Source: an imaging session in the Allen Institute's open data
# Inhibitory cells of visual cortex that are busier on a blank screen than under strong gratings

A strong visual stimulus is expected to recruit the inhibitory cells of the visual cortex. In this mouse it mostly quietened them. Of 491 inhibitory neurons in the upper layers of primary visual cortex, 86% were less active during a fast, high-contrast grating than during plain grey, and 2% were more active. With the animal sitting still, the population's calcium signal stood about three times as far above its floor on an empty screen as through the blocks of gratings.

The depth of suppression was not a fixed property of the stimulus. The same grating suppressed the cells more among fainter gratings than among faster ones. Bouts of fidgeting lifted most of the population for two minutes at a time. And when a slow grating vanished in front of a motionless mouse, the cells dipped together and then rebounded in two beats, about a fifth of a second apart.

## The cells and the experiment

Cortical inhibitory neurons fall into a few families. Parvalbumin (PV) cells inhibit the cell bodies of excitatory neurons. Somatostatin (SST) cells inhibit dendrites and many other interneurons. VIP cells mainly inhibit SST cells, and neurogliaform cells, common in layer 1, spread a slower inhibition. Earlier work gives these families different visual habits. SST cells respond to large, high-contrast gratings, whereas VIP cells prefer faint ones and are suppressed by strong ones (Millman and colleagues, eLife, 2020). In a survey of molecularly identified interneurons, the small Sncg family was uniformly suppressed by visual stimuli and the other families were predominantly excited (Bugeon and colleagues, Nature, 2022).

Here the calcium indicator jGCaMP8s was targeted to all inhibitory families at once, in a five-month-old male mouse. The family of any single cell is unknown. Eight planes, each 400 µm across, were imaged about 11 times a second at depths from 36 to 298 µm, covering layer 1 and layer 2/3. Activity is given as ΔF/F, the percentage by which a cell's fluorescence exceeds its own quiet floor. Differences in ΔF/F are given in points.

The session belongs to a study of learning, but on this day the mouse only watched. Gratings drifted in one of eight directions for two seconds, with one second of grey between them. In a contrast series they drifted at 1 Hz, at contrasts from 5% to 80%. In a drift-rate series the contrast stayed at 80% and the rate ranged from 1 to 15 Hz. Each series ran for 14 minutes, then came six minutes of grey, and then both ran again. There were 1,091 gratings and 27 empty slots, taken to be blank trials of grey. The logged stimulus times were 20 seconds early and were realigned to the cells' responses, leaving latencies uncertain by about 0.1 seconds.

## Grey sustains the population

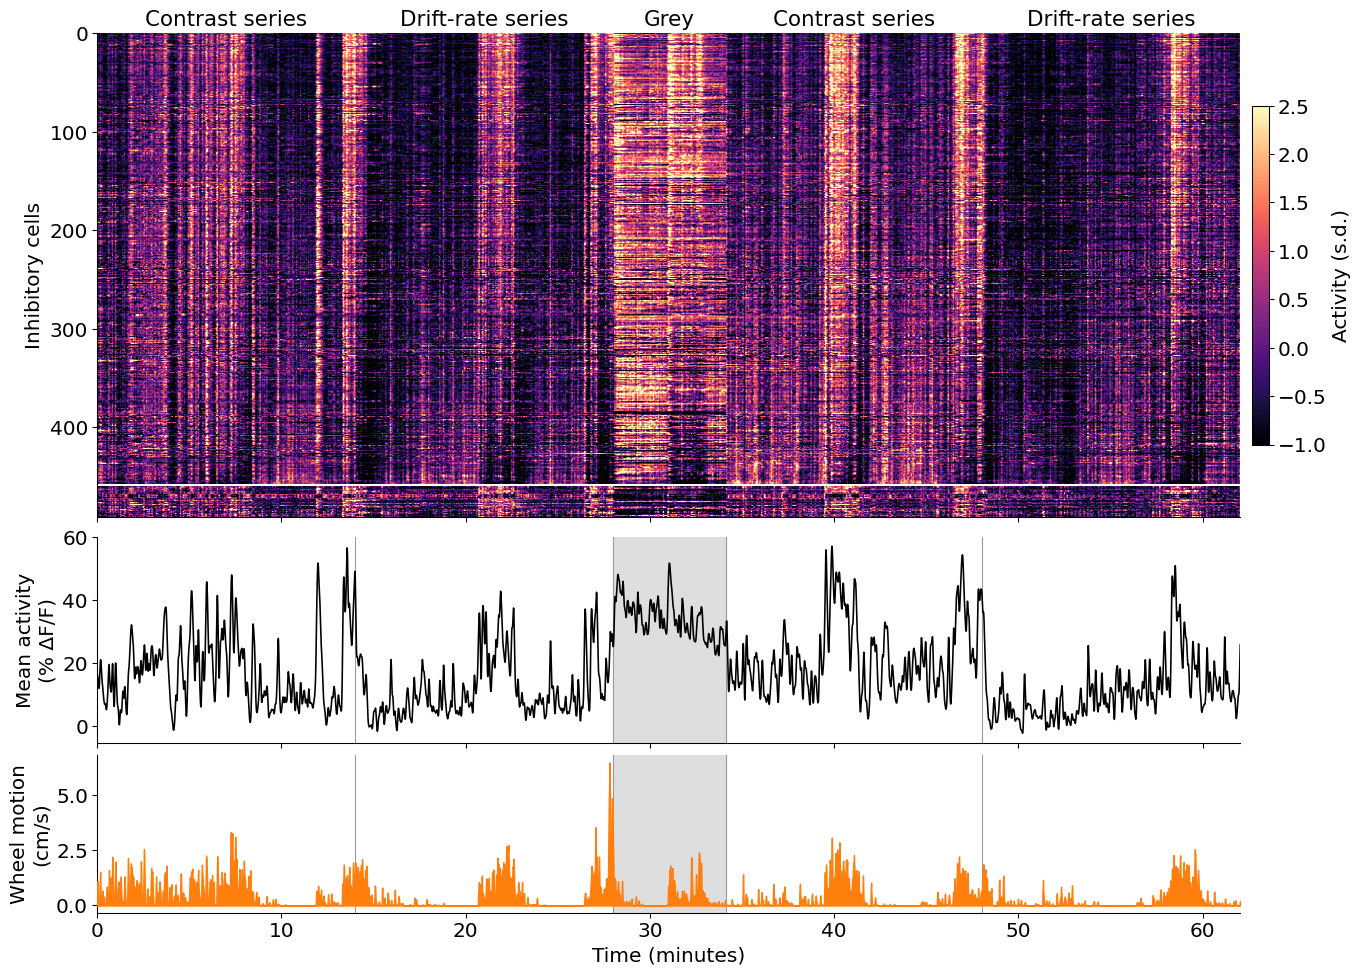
*The whole session. Each row is a cell, with those most excited during movement at the top. The 33 cells below the white line are the minority that slow, strong gratings excite. Underneath are the mean of all cells and the motion of the wheel.*

The grey period stands out as a bright band in the middle of the hour. Counting only times when the mouse was still, the cells averaged 33% ΔF/F on grey and 10% during the grating blocks, and 86% of them were more active on grey. On average, none of the 80 combinations of direction, contrast and drift rate brought the population up to its level in the grey period, although bouts of movement did.

This activity took seconds to build. On blank trials the mean stood at 12% when the previous grating ended, 15% one second later, 24% after two seconds and 30% after three. It could then last for minutes, sagging from 40% in the first minute of the long grey period to 27% in the sixth. When gratings resumed, it fell to 11% within about 12 seconds.

The one-second gap between gratings is therefore not rest for these cells. They are only partway through recovering when the next grating arrives, which can make a weak stimulus look excitatory. During the faintest gratings 74% of cells rose above their level in the preceding gap, but only 9% exceeded their level on blank trials.

The rise on grey is probably a release from suppression, drawn out somewhat by the indicator. A response to a missing, expected stimulus could contribute to its first seconds, but would hardly last six minutes.

## Suppression deepens with contrast and is strongest at 8 Hz

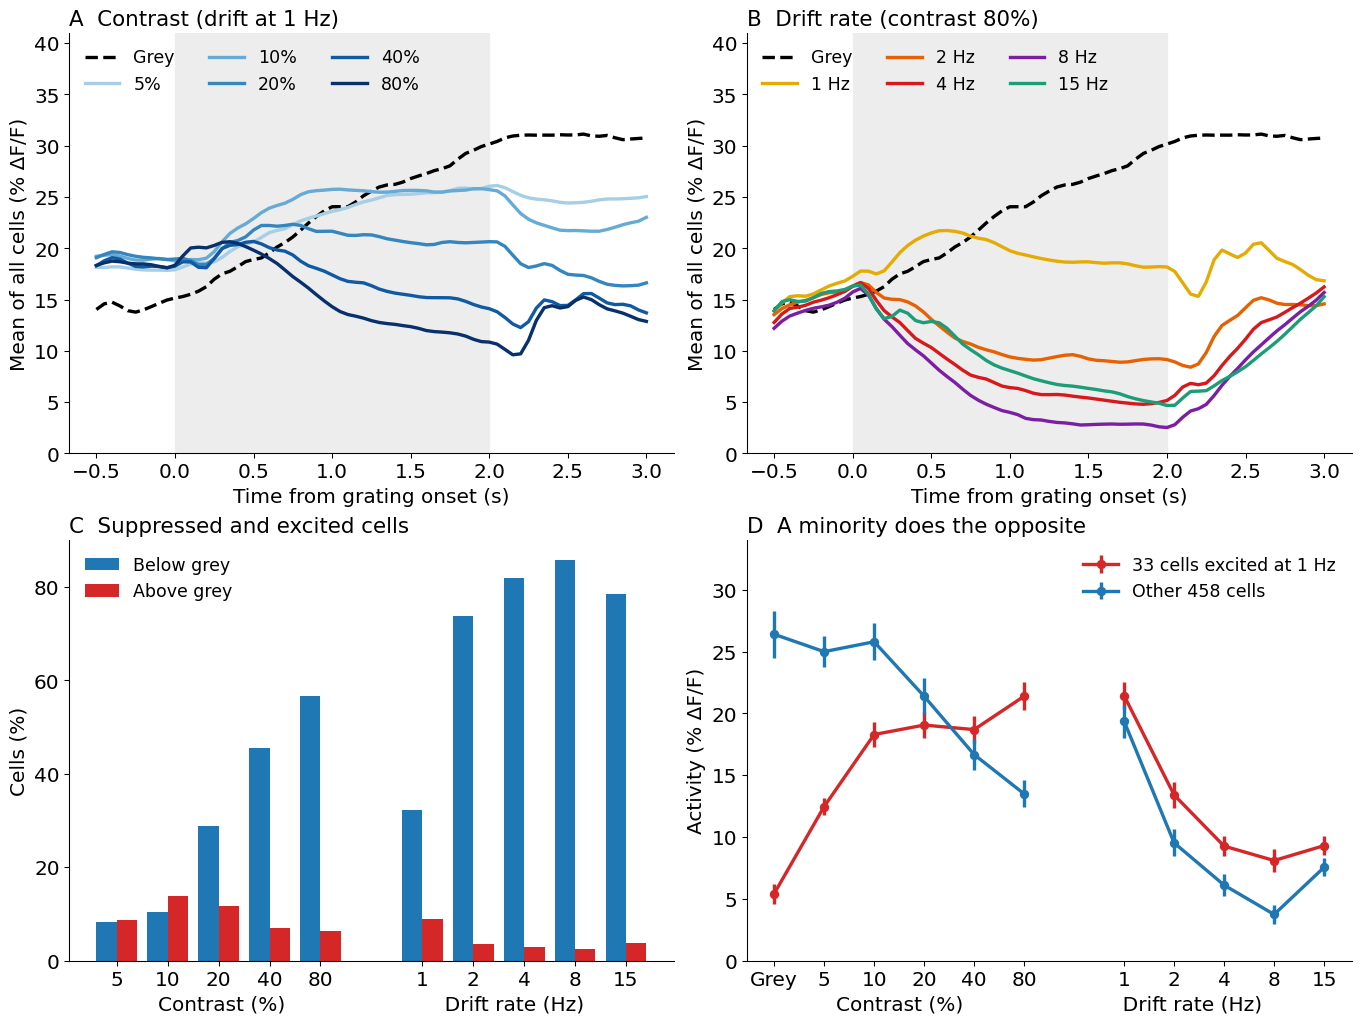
*A and B: mean activity of all cells, with the grating period shaded and blank trials dashed. C: the share of cells significantly below or above their level on blank trials. D: the excited minority compared with the rest, with standard errors across trials.*

Over all trials, faint gratings left the population near its blank-trial level of 25% ΔF/F. The suppressed share of cells was 10% at 10% contrast, 29% at 20%, 46% at 40% and 57% at 80%. But the mouse happened to move more during these gratings than during blanks, which hid some suppression. On still trials alone, the share climbed from 19% at the faintest contrast to 67% at the highest, and at most 7% of cells were excited. In the restless mouse, activity stayed above 30% ΔF/F at every contrast but the highest.

Drift rate mattered even more. Within the drift-rate series, the suppressed share went from 32% at 1 Hz to 74% at 2 Hz, 82% at 4 Hz and 86% at 8 Hz. At 8 Hz the mean signal began to fall within about 0.2 seconds and averaged only 4% ΔF/F. The suppression eased a little at 15 Hz, where 79% of cells were affected. No depth escaped: at 8 Hz at least 77% of the cells in every plane were suppressed, including the plane in layer 1.

The suppression does not come from the mouse falling still. An 8 Hz grating lowered the signal from its preceding level by 11 points in the still mouse and by 10 in the restless one. Nor is it just the glow of surrounding axons and dendrites, since it appeared in 95% of cells in raw fluorescence and in 76% with that background subtracted in full. Bright and dim cells showed it about equally, and it recurred in both halves of the hour.

Averaging over directions does hide some excitation. When each cell was given its own best high-contrast grating, judged on a few separate trials, 10% significantly exceeded their blank-trial level and only 20% remained significantly below it.

VIP and Sncg cells are known to be suppressed by strong gratings, but they are unlikely to make up 86% of the interneurons across these depths. Other families probably take part. One explanation is that the whole local network loses its drive. Mouse visual cortex is inhibition-stabilised even at rest, meaning that inhibitory cells depend heavily on nearby excitatory cells and their firing falls when that excitation is withdrawn (Sanzeni and colleagues, eLife, 2020). A fast grating could suppress the excitatory cells of the upper layers and take the interneurons down with them. This is a guess, because no excitatory cells were recorded.

## A small, deeper group does the opposite

Thirty-three cells, 7% of the total, were excited by the 80%, 1 Hz grating. They were quiet on blank trials, at 5% ΔF/F, and rose to 12% at the lowest contrast, 18% at 10% contrast and 21% at the highest. Their behaviour was stable: of the cells identified as excited from the first half of the session alone, 91% were again above their blank-trial level in the second half.

They became more common with depth. Only 1 of the 103 cells in the two shallowest planes belonged to the group, against 15 of 149 in the two deepest. Twenty-six of the 33 responded differently to different directions. Their preferences repeated between the two halves of the session with a median correlation of 0.78, compared with 0.48 in other cells.

Low activity on grey and excitation by strong gratings suggest SST cells, though the large response at 10% contrast fits less well. Because SST cells inhibit the other families, it is tempting to make this group the source of the suppression. Two observations count against that. First, the group preferred slow drift and fell to 8% ΔF/F at 8 Hz, exactly where the other cells were most suppressed. Second, stronger responses in the group did not go with deeper suppression. In the still mouse, the two sets of cells correlated at +0.34 across all gratings, and at about +0.1 during the strong, slow one. Shared input could mask an inhibitory link, but these cells alone do not explain the effect of fast gratings.

Fast motion had a few takers of its own. Seventeen cells were excited at 15 Hz, seven of them members of the first group. They averaged 29% ΔF/F at that rate, against 8% on blank trials. They are too few, in this sample, to be more than candidates for the missing source of inhibition.

## The same grating suppresses less in faster company

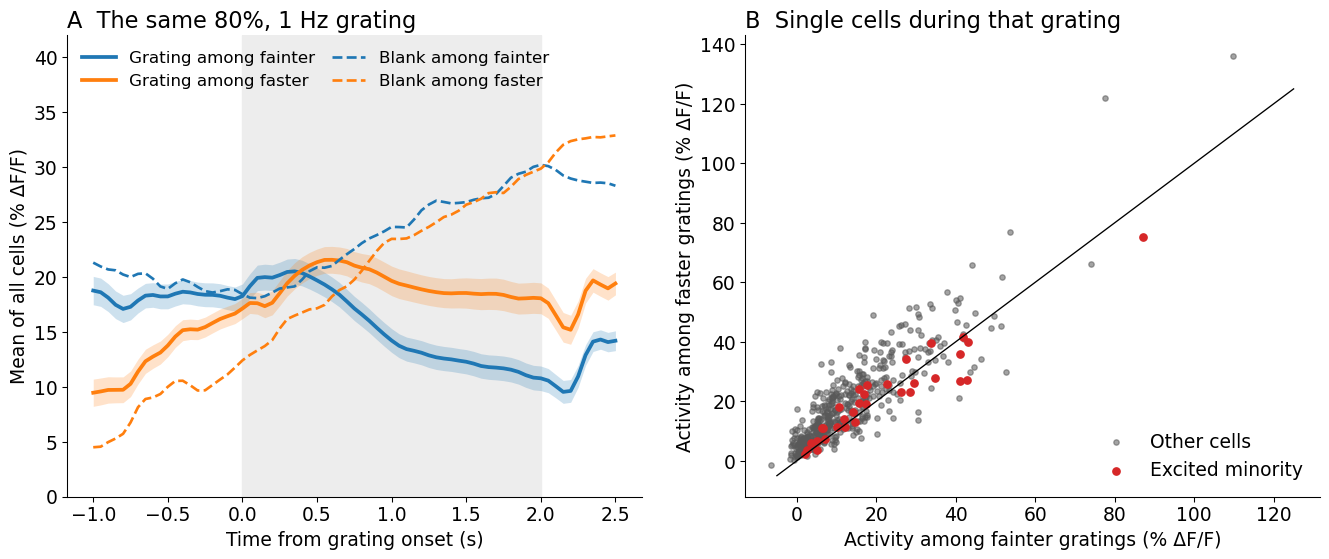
*A: mean activity during an identical grating in the two series, with standard errors across trials and blank trials dashed. B: cells above the diagonal were more active when the grating appeared among faster ones.*

The 80%, 1 Hz grating occurred in both series, 109 times in each. It was the strongest stimulus in one and the slowest in the other. Across the four blocks in order, activity during it averaged 14%, 20%, 14% and 19% ΔF/F. Blank trials reached about 25% in both series, so the grating suppressed the population in both, but about half as deeply among faster gratings.

Measured from just before its onset, activity fell by about 4 points among fainter gratings and rose by about 4 among faster ones. The rise is better read as recovery from the preceding fast grating than as excitation. Blank trials also climbed more in the drift-rate series, by 14 points against 7.

Among faster gratings, 55% of cells reached a significantly higher level and 4% a lower one. A difference of about 5 points remained after allowing for movement and time in the session. It also appeared on the 43 trials that followed the same grating in either series, which hints at a memory longer than one trial. The excited minority did not shift, averaging 21% ΔF/F in both settings.

Adaptation is the likeliest cause. Interneurons in this area are known to adapt to contrast in both directions, some weakening and some strengthening (Heintz and colleagues, Nature Communications, 2022). A plausible account is that a steady diet of strong, fast gratings tires the pathway that suppresses these cells. The effect rests on four blocks, in which average contrast and average speed changed together.

## Restlessness lifts most cells and lowers a few

This mouse hardly ran, advancing about four metres in the hour. It did rock and shuffle the wheel. After a restless first nine minutes, most of this movement came in seven bouts of 90 to 141 seconds, beginning every 4 to 11 minutes.

These small movements, of around 1 cm/s, came with changes as large as those caused by the gratings. Mean activity was 10% ΔF/F on still trials and 29% on restless ones. With the stimulus accounted for, 72% of cells rose significantly with movement and fewer than one in ten fell. Those that fell were about three times as common down to 184 µm as below it.

The cells did not simply track the wheel. In each of the five bouts that lay wholly within grating blocks, they were more active near the start than near the end. The average rise faded from 21 points to 15, although the wheel moved just as much. This suggests arousal, which may peak as a bout begins, more than movement itself.

One bout happened on the grey screen, and there the population rose by only 4 points. That small average concealed a redistribution. Cells that rose with movement during gratings gained 11 points, and those that fell with it lost 15. Across cells, the effect of restlessness on grey matched its effect during gratings with a rank correlation of 0.70. Cells thus kept their rank better than their sign: about a third of those that rose during gratings fell on grey. Bugeon and colleagues found that differences in state dependence follow molecular subtype and the expression of excitatory or inhibitory acetylcholine receptors, which makes acetylcholine a reasonable suspect here.

## In the still mouse, the end of a grating sets off a brief rhythm

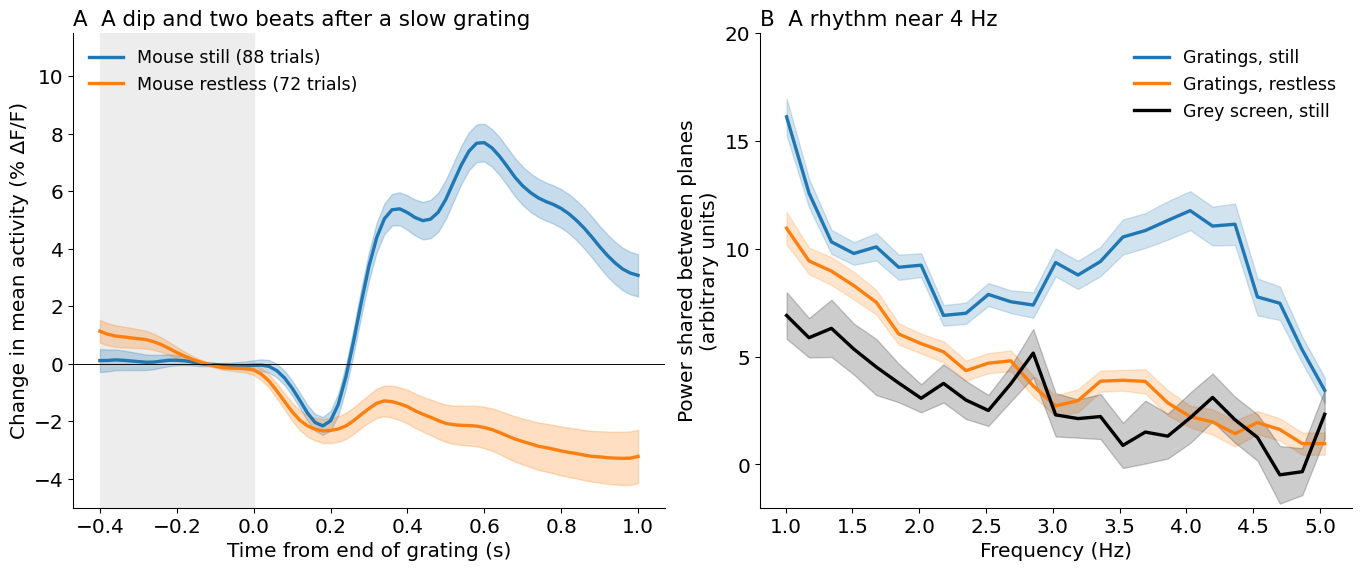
*A: mean activity after an 80%, 1 Hz grating disappears, with standard errors across trials. B: the strength of frame-to-frame fluctuations shared by two separate sets of imaging planes.*

When a strong, slow grating ended, the population first dipped, reaching a trough about 0.2 seconds later. The dip was the same size in the still and the restless mouse. What followed was not. In the still mouse activity jumped to a first peak just before 0.4 seconds and a second at 0.6 seconds, with the same timing in both halves of the session.

The first jump measured 6.2 points and was significant in 73% of cells, or 58% with the background glow subtracted in full. In the restless mouse it measured 0.6 points and involved 22% of cells. It was also particular about the stimulus. It was all but absent at contrasts of 20% and below, about half size at 40%, and much weaker after drift at 4 Hz or faster. The gratings that suppressed most deeply were thus followed by a smooth recovery, and the jump cannot be a simple rebound in proportion to suppression.

The spacing of the beats matches a rhythm near 4 Hz that was shared across planes during the grating blocks. In the still mouse, power between 3.5 and 5 Hz was about four times that in the restless mouse, and at least four times that in the still mouse facing continuous grey. The rhythm did not just echo fast drift, being strongest in the contrast series, where the onset of 10% and 20% gratings also set it off. Its dependence on the stimulus, and its fixed timing, make breathing or brain motion an unlikely source.

Electrical and voltage-imaging studies describe bouts of 3–5 Hz activity in mouse visual cortex that visual stimuli can trigger. They have been tied to the loop between thalamus and cortex, although a thalamic origin during passive viewing is disputed (discussed by White and colleagues, Communications Biology, 2026). The beats seen here are probably that rhythm. A sudden change of visual input may silence the circuit briefly and set it ringing, unless arousal damps it. If so, most interneurons of the upper layers are swept into its first cycle.

## Spontaneous and evoked activity share some of their structure

Although the cells were more active on grey, they were less correlated there. In the still mouse, the average pair had a correlation of 0.10 on grey, against 0.25 for trial-to-trial fluctuations during gratings. The shared fluctuation was about as large on grey, but each cell varied more on its own.

Pairs that fluctuated together on grey tended to do so during gratings too. The two patterns of pairwise correlation matched at 0.37. The match was 0.36 with the dominant shared fluctuation removed, and 0.31 for cells in well-separated planes, so neither one global signal nor optical overlap explains it. Similarity of stimulus preference was a poorer guide to partnership on grey, at 0.18. How closely a cell followed the population on grey said little about how deeply gratings suppressed it, with a correlation of 0.05.

The likely reading is that stable subgroups of interneurons share inputs or connections whatever is on the screen, and that visual suppression is imposed across those subgroups.

## How far this reaches

These are observations from one hour in one largely stationary mouse. The breadth of the suppression disagrees with the mostly excitatory responses that Bugeon and colleagues reported, perhaps because the gratings here were often fast and suppression was judged against blank trials. Calcium may also reflect firing differently in different families, and cells with little activity may have been missed. No record of the eyes was available, so squinting or eye movements during fast gratings cannot be excluded. Finally, less calcium in inhibitory cell bodies does not show that excitatory cells were freed to fire. They may have been falling silent too.

